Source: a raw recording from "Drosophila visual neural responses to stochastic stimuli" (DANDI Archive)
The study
The authors image neurons of the motion-detection circuit in the optic lobe of living fruit flies viewing visual stimuli. They alter ion channel expression in single cell types to ask how the timing of excitatory and inhibitory inputs relates to the speed tuning of motion detection.

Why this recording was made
It is one of many in the collection, from a female control fly with no manipulation listed (Tm3_GC6f). Tm3 neurons, excitatory medulla inputs to the T4 motion detectors, are imaged with GCaMP6f, which brightens as calcium rises. One two-photon fluorescence panel (930 nm excitation). The clip runs from 0 to 59.69 s in 195 frames, about 0.31 s apart, each averaging 4 raw frames at a stated 13 Hz (the series header says 3 Hz, taken to be an error), so faster changes are blurred. Contrast is fixed; the image is lightly smoothed and enlarged 2x. Stored frames appear already motion-corrected, so black margins or jumps may occur; bleaching is not corrected. Stripes or uniform flicker are probably stray stimulus light. Stimulus content and times, scale and orientation are not recorded, and no structures are labelled. The clip was not chosen for its content and may be uneventful.
Question for this clip: does the fluorescence of the Tm3 neurons change over the minute, and if so where, when and how?

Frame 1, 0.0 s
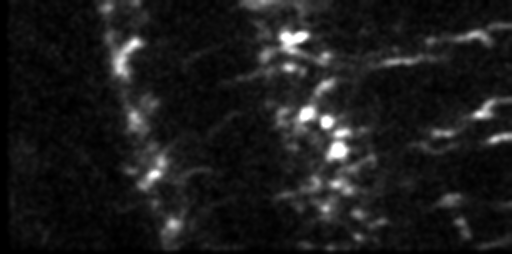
Tm3 neurons are columnar cells of the fly's medulla that pass brightening signals to the motion detectors. From other work, each has its cell body in the outer cortex, an arbor in distal medulla layers where it collects input, chiefly from L1, a proximal arbor that excites T4 dendrites in layer M10, and an axon continuing to the lobula. L1 hyperpolarises to light and so releases less inhibitory glutamate; Tm3 is relieved of inhibition, depolarises and admits calcium. Knocking down the glutamate-gated channel in Tm3 alone does not abolish its light response, so parallel routes, GABA among them, contribute (PMC6845231). T4 compares this excitation with differently timed inputs, which is why Tm3's response timing matters for speed tuning.

Here the arbors form two layers, a narrow band and a broader cluster of varicosities, joined by faint fibres that are probably axon shafts crossing the medulla. Longer neurites run on beyond the cluster, either toward cell bodies or the lobula; without a recorded orientation I cannot say which layer is proximal.

GCaMP6f is already bright in several compact swellings, some at the display limit, while neighbouring processes are dim. These are probably boutons or dendritic knots, but one frame cannot separate high calcium from dense indicator or favourable focus. Whether any column is responding must be judged against later frames.

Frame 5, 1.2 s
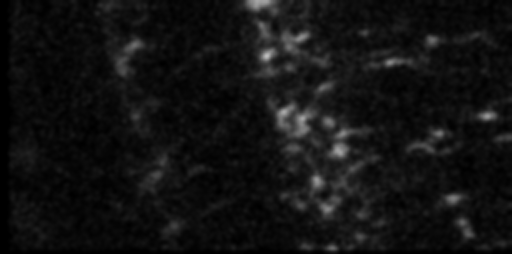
Tm3 neurons are probably coming down from a calcium-rich state across several columns at once, although the light has not gone. GCaMP6f edges up until 0.3 s, then falls steeply. By 1.2 s the narrow layer keeps about a fifth of its peak and the broad layer just under half. The earlier glow therefore was not just dense indicator.

The diffuse background, probably stray stimulus light, stays nearly level throughout. The scene therefore probably did not darken, and returning glutamate from L1 at light-off is an unlikely cause. A transient response that declines under continuing light fits better; in other flies, Tm3 answers light flashes transiently (PMC6845231). The narrow layer's time constant, about 0.5 s, includes GCaMP6f decay.

The drop is not uniform. Varicosities at the edge of the broad layer facing the narrow one lose much less than the saturated swellings, as do some outlying neurites. These processes probably hold a more sustained calcium signal, though small tissue movement could alter which fibres are visible.

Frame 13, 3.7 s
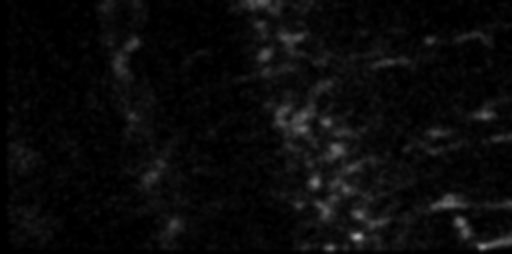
Tm3 calcium falls to its floor as the light goes off. The diffuse background, probably stray stimulus light, holds until 1.5 s, then drops by about 60% by 2.2 s and stays low, so the scene most likely darkened. The saturated swellings and the narrow layer had already lost most of their signal under the light, so darkness takes away only the remainder.

The varicosities facing the narrow layer behave differently. They hold a plateau until light-off, then fade to about half between 1.8 and 3.1 s, beyond what the loss of stray light explains. They probably carry a sustained response that lasts as long as the light, as opposed to a late one, and L1's glutamate returning in the dark would end it.

Some neurites do the reverse. A long neurite beyond the cluster and a bouton-like swelling at the broad layer's margin brighten several-fold and about twofold as darkness begins, peak near 2.8 s and then decline. They keep their places and outlines, so they are probably processes excited by darkening, perhaps from another labelled cell type, since Tm3 normally answers brightening. A focus shift tied to the light is less likely but possible. By 3.7 s the background begins to return, with no convincing Tm3 response yet.

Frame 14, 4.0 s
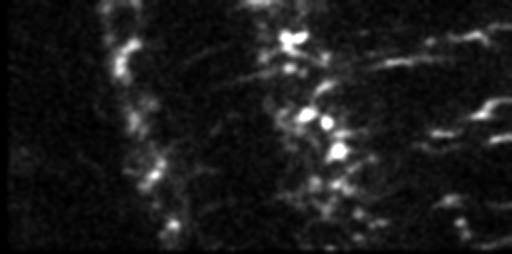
Tm3 neurons across several columns take in calcium as the light returns. In a single 0.3 s step, GCaMP6f in the narrow layer rises about sevenfold and in the broad layer about threefold, and several swellings reach the display limit. The diffuse background, probably stray stimulus light, jumps back to its opening level in the same step, having begun to rise just before. That timing makes this a light-on response, and brightening that relieves Tm3 of L1's inhibition is the likely cause. GCaMP6f can rise this fast.

The response is uneven. The V-shaped knot gains about fivefold in place, while the varicosities facing the narrow layer gain less than twofold. The long outlying neurite and the marginal swelling that had been bright since 2.2 s fade instead, as expected if darkness excites them and light suppresses them. Opposite changes in neighbouring processes therefore do not need a focus shift, although a small one cannot be excluded. The pattern of bright structures closely matches the opening frame, so the clip probably began just after a light-on.

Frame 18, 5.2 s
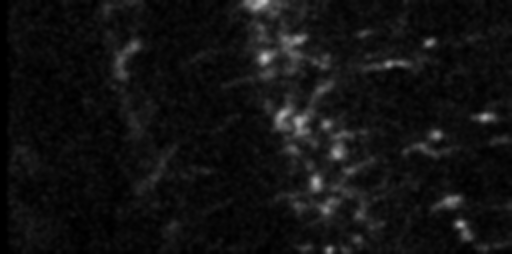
Tm3 neurons again hold high calcium only briefly and then lose it while the light stays on. GCaMP6f edges up at 4.3 s, begins to fall by 4.6 s and keeps dropping to 5.2 s in both layers, whereas the stray-light background hardly changes. The decline is therefore probably adaptation or returning inhibition within the circuit, spread out by GCaMP6f decay, and not the end of the stimulus. The V-shaped knot fades stepwise while keeping its outline, as a calcium transient should.

The sequence repeats the opening second closely, in time and in the set of structures that brighten. Together with the light jump at 4.0 s, this points to a repeated full-field flash more than to tissue passing through focus.

Varicosities facing the narrow layer fall to a plateau well above their dark level, so they probably carry a more sustained response than their neighbours. The narrow layer is the most transient, keeping about a sixth to a fifth of its peak by 5.2 s. An oval swelling beside the spared varicosities looks irregular once it fades, probably because an overlapping process is uncovered, although a slight focus change could add to this.

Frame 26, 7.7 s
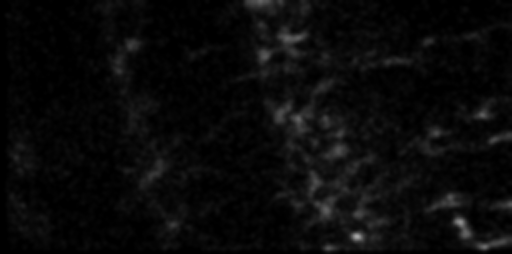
Tm3 calcium settles to its dark level in two stages. Most of the broad layer and nearly all of the narrow layer have already declined under the light by 5.5 s. The stray-light background then drops between 5.5 and 6.2 s, a second light-off, and the varicosities facing the narrow layer, which had held a plateau until then, fade to little over half with nearly the same outlines. This supports a sustained, light-dependent signal in those processes, which may belong to differently driven arbors or to Tm3 compartments with steadier calcium.

The narrow layer weakens and partly recovers by 7.7 s, too little to call a new response.

The outlying long neurite and the swelling at the broad layer's margin brighten again as darkness begins, and decline later in the dark, just as they did after the first light-off. A response repeated at the same phase is better explained by excitation on darkening than by slow drift. These processes are probably not typical Tm3, whose calcium rises with light. The light spent about 2 s on and 2 s off, so the next light-on is due near 8 s.

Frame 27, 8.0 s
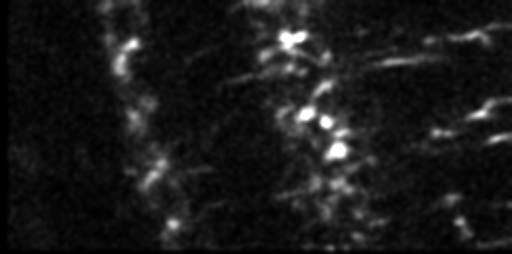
Tm3 neurons in several columns take in calcium together at a second observed light-on. Within one 0.3 s step, the stray-light background returns to its earlier high level and GCaMP6f jumps about sixfold in the narrow layer and nearly threefold in the broad layer. The V-shaped knot and several compact swellings reach the display limit. The narrow layer brightens with nearly the same outlines, as expected if calcium rises in arbors that stay in focus.

This rise comes 4 s after the last and again with the light, so a repeating flash, about 2 s on and 2 s off, is the likely drive. L1's lowered glutamate release in light would relieve Tm3 of inhibition each time.

The varicosities facing the narrow layer respond too, gaining about one and a half to two times over their dark level, far less than the V. The bright swelling at the broad layer's far end and the outlying neurite that had lit up in the dark fade as the others rise, so light and darkness excite different processes side by side. Some swellings change shape, probably because brighter ones mask their neighbours; a small focus change could contribute.

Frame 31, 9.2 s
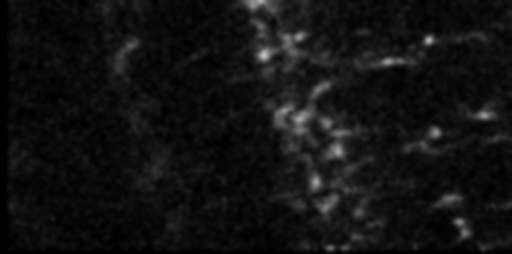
Tm3 neurons lose calcium again within about a second while the light remains on, repeating the falls that followed the 4.0 s light-on and the opening bright state. GCaMP6f climbs slightly at 8.3 s, slips by 8.6 s and is well down by 9.2 s, yet the stray-light background stays high. Three such falls under steady light show that these Tm3 arbors signal the onset of brightening much more than its duration. Returning inhibition or adaptation upstream could produce this; GCaMP6f decay slows what we see.

The V-shaped knot, the hooked process and the round swellings dim while largely keeping their shapes, which favours falling calcium over loss of focus.

The narrow layer falls first and furthest, to about a fifth of its peak by 9.2 s, against just under half in the broad layer. More transient calcium in that arbor is possible, but saturation hides the true peak in the broad layer.

Varicosities facing the narrow layer keep a much larger share of their peak. This repeats in each cycle, so a more sustained response is likely there.

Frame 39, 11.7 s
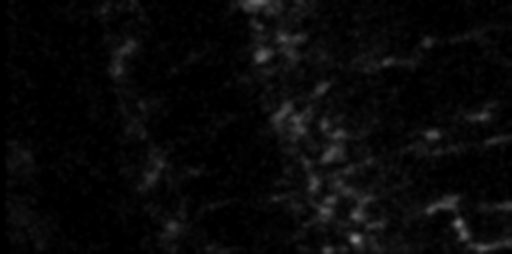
Tm3 neurons return to a low calcium level as the light goes off for the third time. The stray-light background holds until 9.5 s, is about halfway down at 9.8 s and reaches its floor by 10.2 s. Most of the broad layer and nearly all of the narrow layer had already declined under the light, so they lose little more.

The varicosities facing the narrow layer fade mainly after light-off and are weak by 11.4 s, in place. As in both earlier cycles, their decline follows the light, so they probably carry a sustained light response and are not simply late. The narrow layer stays weak to 11.7 s, with only a slight recovery.

The outlying long neurite and the swelling at the broad layer's margin brighten within half a second of darkness, peak between about 10.2 and 10.8 s and then decline. Three repetitions locked to light-off make excitation by darkening the best reading of these processes, which probably belong to another labelled cell type. Tissue movement locked to the light remains a weaker alternative, because the neurites light up along an outline already visible in the light.

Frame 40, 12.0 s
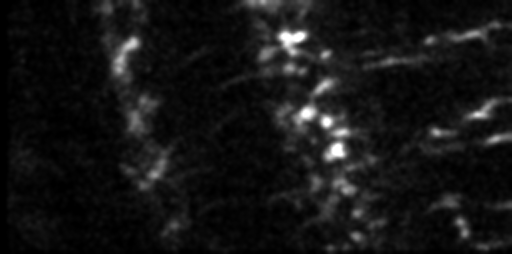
Tm3 neurons across several columns take in calcium together at another brightening, 4 s after the 8.0 s rise and again within one 0.3 s step. This time the stray-light background climbs only to about two-fifths of the way from its dark level to its earlier flash level, so the scene probably went from dark to an intermediate brightness. Even so, GCaMP6f rises about fivefold in the narrow layer and nearly threefold in the broad layer, and the V-shaped knot and several swellings reach the display limit. From darkness, even a dimmer field is a large contrast step, which may be why the response stays strong.

Light-on that relieves Tm3 of L1's inhibition explains a shared rise with this timing. The narrow layer brightens near its former outlines, which supports calcium entry.

The varicosities facing the narrow layer brighten as well, by about half over their dark level, much less than the V. The far-end swelling and the outlying neurite that responded to darkness do not join the rise.

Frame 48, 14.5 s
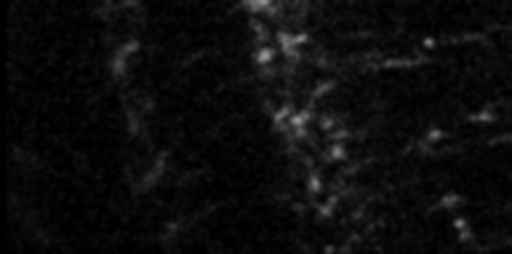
Tm3 neurons lose calcium once more after a short shared excitation, under light that persists at its new intermediate level. GCaMP6f climbs to a peak at 12.3 s that nearly matches those of the full flashes, is already falling at 12.6 s, drops quickly until about 13.5 s and then only slowly. The background neither returns to dark nor rises to flash level, so this is again a transient response to the brightening and not a response to light ending.

The V-shaped knot, the elongated process below it and the round swellings dim together through intermediate levels while largely keeping their outlines, so loss of focus explains little of it. The narrow layer fades in step, and its hooked arbor remains faintly recognisable.

Several outlying neurites also peak at 12.3 s and then dim with the broad layer, so at least some share its drive. Varicosities facing the narrow layer rise less and fade least, and by 14.5 s they rival the swellings that had outshone them. The neurite that used to light up in darkness stays dim under steady light, as an OFF-excited process should.

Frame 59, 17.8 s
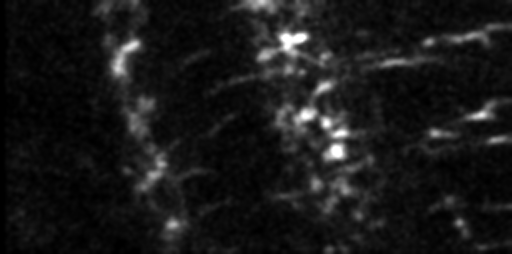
Tm3 neurons stay at low calcium for about two seconds under steady intermediate light, then take it in together across several columns. No rise comes at 16.0 s, when the flash spacing predicted one, and the background shows why: there was no light-on step at that time. The flash sequence had ended with the 12 s brightening.

The climb is more graded than the earlier jumps. GCaMP6f starts up at 16.9 s, is modestly higher in both layers by 17.2 s and reaches the display limit in several swellings by 17.8 s. The stray-light background, nearly steady until about 17 s, rises above its average at 17.5 and 17.8 s without approaching flash level. A flickering light whose brighter moments drive Tm3 would fit, but each frame averages over 0.3 s and hides faster flicker.

The V-shaped knot, elongated process, round swellings and narrow-layer hooked arbor brighten mostly in place, good evidence for calcium entry. Several outlying neurites rise too, and thin fibres, probably axon shafts, emerge between the layers. Varicosities facing the narrow layer gain only modestly, consistent with their weaker modulation before.

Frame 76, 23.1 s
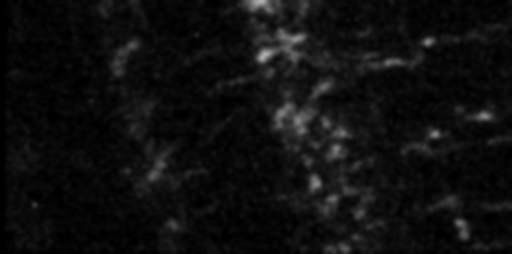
Tm3 neurons hold calcium high for several seconds under a fluctuating light, instead of giving one brief transient per flash. GCaMP6f dips in both layers at 18.8 s, recovers by 19.4 s, stays high through about 21.5 s, then falls to 23.1 s. The stray-light background now swings up and down around its intermediate level, far more than it did between 13 and 17 s, and settles again from about 21.8 s. Its average hardly changes, so Tm3 is probably driven by the repeated brightenings within the flicker and not by more light overall. The dip near 18.8 s follows the dimmer moments at 18.2 to 18.5 s.

The V-shaped knot, elongated process, round swellings and hooked arbor keep their places and most of their outlines, so calcium explains this better than focus.

The final fall is staggered: the round swelling below the elongated process has weakened by 21.2 s, the narrow layer by 22.2 s, and the V-shaped knot drops mainly afterwards. Several outlying neurites and probable axon shafts fade too, suggesting a shared drive. Varicosities facing the narrow layer vary less and rival the V by 23.1 s, so their weaker modulation is probably partly biological.

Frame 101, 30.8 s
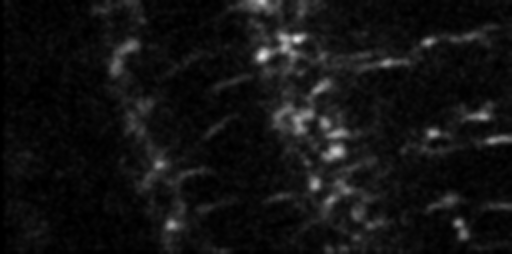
Tm3 neurons stay at low calcium for about four seconds while the light is quiet, then take it up again in steps. GCaMP6f is near its floor from 23.4 s and lowest around 26.5 s. Over this stretch the stray-light background varies little. Both layers then brighten together at 27.1 s within one 0.3 s step, about 10 s after the previous rise near 17 s, and the background starts to swing again.

The climb is not smooth. The background dims below its average at 27.4 and 27.7 s, and Tm3 falls almost back to its floor by 27.7 s; as the light recovers, GCaMP6f rises again to peaks at 28.6 and 29.5 s and has partly fallen by 30.8 s. So Tm3 follows individual brightenings and dimmings of the flicker, blurred by indicator decay, without a slow build-up.

The V-shaped knot, elongated process, round swellings and hooked arbor brighten in place, which favours calcium over focus. One arm of the V leads at 27.1 s, perhaps because different neurites contribute to it. Probable axon shafts emerge by 28.3 s and remain clear at 30.8 s. The swelling beside the V is brighter at 30.8 s than at 29.5 s while the V fades, again a slower or steadier signal.

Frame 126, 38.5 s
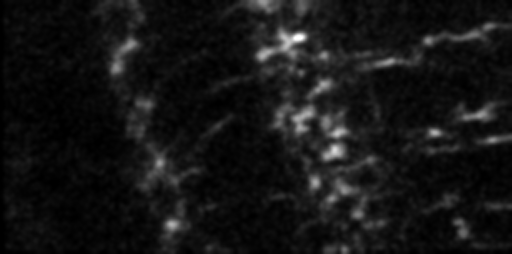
Tm3 neurons follow a few more brief excitations, clear their calcium for about five seconds, and then take it in again. GCaMP6f peaks at 31.1 s and more weakly at 32.0 s, in the V-shaped knot, the hooked arbor and, less strongly, the round swellings. Both layers then drop by 32.6 s and stay low, apart from a small bump at 33.5 s, reaching their floor near 35.7 s. The stray-light background becomes quiet over the same stretch, with no change in its average, so a fall in light contrast is the likely reason.

After slight, uneven recovery from 36 s, both layers rise steeply together at 37.8 s and stay high at 38.5 s. Rises near 17, 27 and 37.8 s make an alternation of roughly 10 s, about half of it active, likely. Most structures brighten in place, and probable axon shafts re-emerge between the layers.

The isolated varicosity facing the narrow layer stays bright throughout the low phase and gains little at the rise, so it carries steadier calcium or denser indicator than its neighbours. The swelling beside the V also stays bright and looks elongated at 38.5 s, as an adjoining process or a small focus shift would make it.

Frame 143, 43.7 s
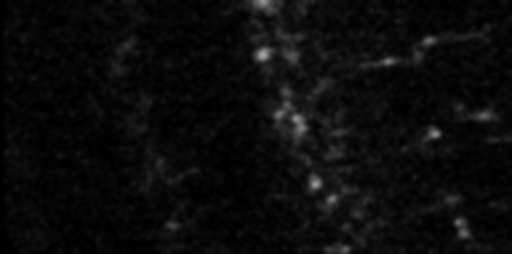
Tm3 neurons track a strongly flickering light and then clear calcium when it quietens. GCaMP6f falls by 39.4 s, rebounds at 39.7 s, falls again to 40.3 s, and peaks at 40.9 s. It dips at 41.2 s, peaks again at 41.8 s, drops by 42.8 s and is near its floor by 43.7 s. The stray-light background is bright at 40.9 s, dark at 41.2 s and bright again by 41.8 s, so Tm3's double peak follows the light. This is the clearest case of Tm3 calcium following single swings of the flicker. From 42.2 s the background steadies at an unchanged average, and calcium then drops.

The V-shaped knot, elongated process, round swellings and hooked arbor follow this course mostly in place, so calcium explains it better than focus. The V reaches the display limit again at 40.9 s, which argues against severe bleaching.

Probable axon shafts between the layers fade and re-emerge with the arbors, and most are lost by 43.7 s. The isolated varicosity facing the narrow layer fades only modestly and several outlying swellings stay visible throughout, supporting steadier calcium or denser indicator there. The swelling beside the V is elongated when calcium is high and compact at 43.7 s, so an adjoining process probably lights up.

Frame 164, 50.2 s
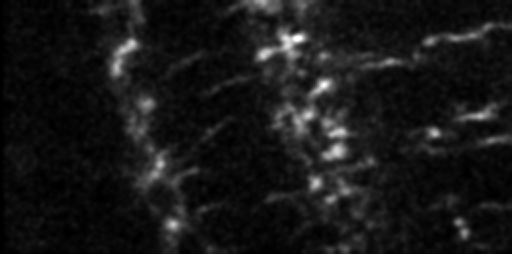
Tm3 neurons stay at low calcium for about three more seconds, then take it in together and hold it high. GCaMP6f sinks to its weakest near 46.8 s with only slight flickers on the way. Both layers step up at 47.1 s and again at 47.4 s, dip a little, then rise more slowly to a peak at 50.2 s. This onset comes about 10 s after the 37.8 s rise, continuing the alternation. The stray-light background was steady around its intermediate level during the low, so this was not a dark period; it brightens at 47.1 s, fluctuates more strongly and is brightest at 50.2 s. Renewed flicker that repeatedly relieves Tm3 of L1's inhibition is the likely drive.

Nearly all structures brighten in place, so calcium entry explains this better than focus. The swelling beside the V becomes joined to it by a bright arm as calcium rises, supporting the idea of an adjoining process lighting up. Probable axon shafts re-emerge by 48.0 s, and a long outlying neurite brightens along its length, suggesting shared drive. The isolated varicosity gains only about two-fifths over its low level and a pair of outlying swellings barely changes, while the V gains several-fold, so the first two are weakly modulated.

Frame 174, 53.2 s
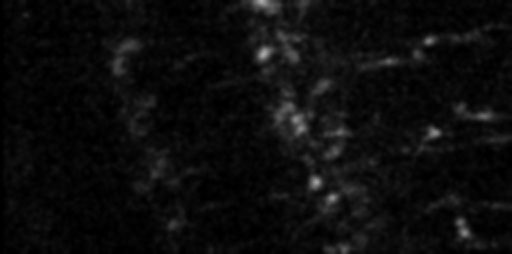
Tm3 neurons lose their sustained excitation in stages and clear calcium across both layers. GCaMP6f slips a little by 51.1 s, drops steeply by 51.7 s and is lower again at 53.2 s. The stray-light background, bright at 50.2 s, falls back to its usual average and fluctuates less from about 51.7 s, roughly 5 s after the active period began. The likely cause is therefore the end of the strong flicker, with less brightening to relieve Tm3 of L1's inhibition, and not darkness.

The narrow layer loses proportionally more signal, and the probable axon shafts fade with it. In the broad layer, the V-shaped knot and round swellings recover slightly at 52.3 s. A two-lobed knot nearby dims at that moment, and the bright arm joining the V to its neighbouring swelling reappears, then is lost again. Because these changes oppose each other, a small focus shift probably contributes, so the arm is not a clean calcium signal.

The isolated varicosity loses about a quarter and the paired outlying swellings little, against nearly three-quarters in the V, so these remain the more weakly modulated structures.

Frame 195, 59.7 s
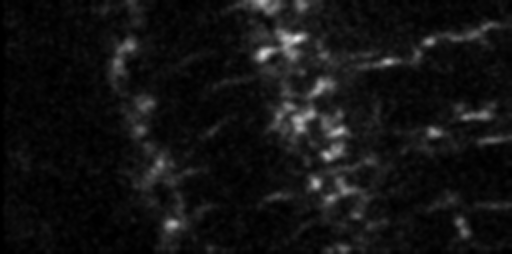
Tm3 neurons spend about four more seconds at low calcium, then take it in together once more. GCaMP6f hovers near its floor from 53.2 to 56.9 s, steps up in both layers at 57.5 s, peaks near 58.2 s and has partly fallen at 59.7 s, mainly in the narrow layer. The rise comes about 10 s after the one at 47.1 s, again as the stray light leaves a quieter stretch of unchanged average. The V-shaped knot, elongated process, round swellings and hooked arbor brighten in place, and probable axon shafts emerge between the layers. Renewed flicker that relieves L1's inhibition would fit.

The arm joining the V to its neighbouring swelling returns with the rise, again favouring an adjoining process that lights up. The isolated varicosity fluctuates from frame to frame without a clear rise or fall, fitting weak modulation more than an opposing signal.

Over the minute, Tm3 fluorescence changes repeatedly in both layers: with each light-on every 4 s until 12 s, then in active and quiet periods of about 5 s each. The V's bright final peak, and low periods that lose only about a tenth of their brightness from 22 s on, argue against severe bleaching.

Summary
Tm3 neurons carry brightening signals across the fly medulla. From other work, light lowers L1's inhibitory glutamate release, with GABA also involved (PMC6845231); calcium enters, and their proximal arbors excite T4. Here GCaMP6f reports calcium in a narrow and a broad arbor layer, with probable axon shafts between them. Stray light in the background probably shows what the fly saw.

Until 12 s that light alternated, about 2 s on and 2 s off. Tm3 calcium jumped within 0.3 s of each light-on (4.0 and 8.0 s; the clip opens just after another) and fell within about a second while the light stayed on. At 12.0 s the light rose from dark to an intermediate level, and Tm3 responded nearly as strongly.

Afterwards the average light was steady, but its flicker alternated between stronger and weaker periods of about 5 s. Tm3 was active near 17 to 22, 27 to 32, 37.8 to 42, 47 to 51.5 and from 57.5 s, and low between.

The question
Answered for whether, where and when; mostly for how. Tm3 fluorescence changes repeatedly, in both layers and across several probable columns, every 4 s until 12 s and then every 10 s. The 7.7 and 8.0 s frames show the dark and light-on states. After 22 s the broad layer is about 1.8 times brighter in active than in quiet periods, while the light's fluctuation is about 2.5 times larger at nearly equal average. Two other control flies show the same 10 s alternation with flicker. Tm3 therefore probably follows brightening and contrast, not mean light. Exact amplitude and kinetics remain open: bright swellings reach the display limit, sampling is about 0.3 s, and stray light is an indirect record of the stimulus.

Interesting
1. Tm3 activity followed the strength of the flicker at constant average light. Because calcium rises more on brightening than it falls on dimming, flicker may be rectified into sustained calcium. Confidence in the link is high, in the mechanism moderate. The logged stimulus with unsaturated, unaveraged frames would give the true filter and show whether gain adapts.

2. Outlying neurites and a marginal swelling brightened after all three light-offs, and hardly at all later. They are probably excited by darkening and may belong to another labelled cell type. Confidence in the timing is high, in the identity low; light-locked movement is a weaker alternative. Single-cell labelling would test this.

3. The narrow layer was more transient: 1.2 s after its peak it kept about 5% of its light response, against about 18% in the broad layer. Varicosities facing it held a plateau until light-off. Arbors may differ in calcium clearance or input, but saturation distorts the ratio. Confidence is moderate. Unsaturated imaging of both arbors of single Tm3 cells would test it.

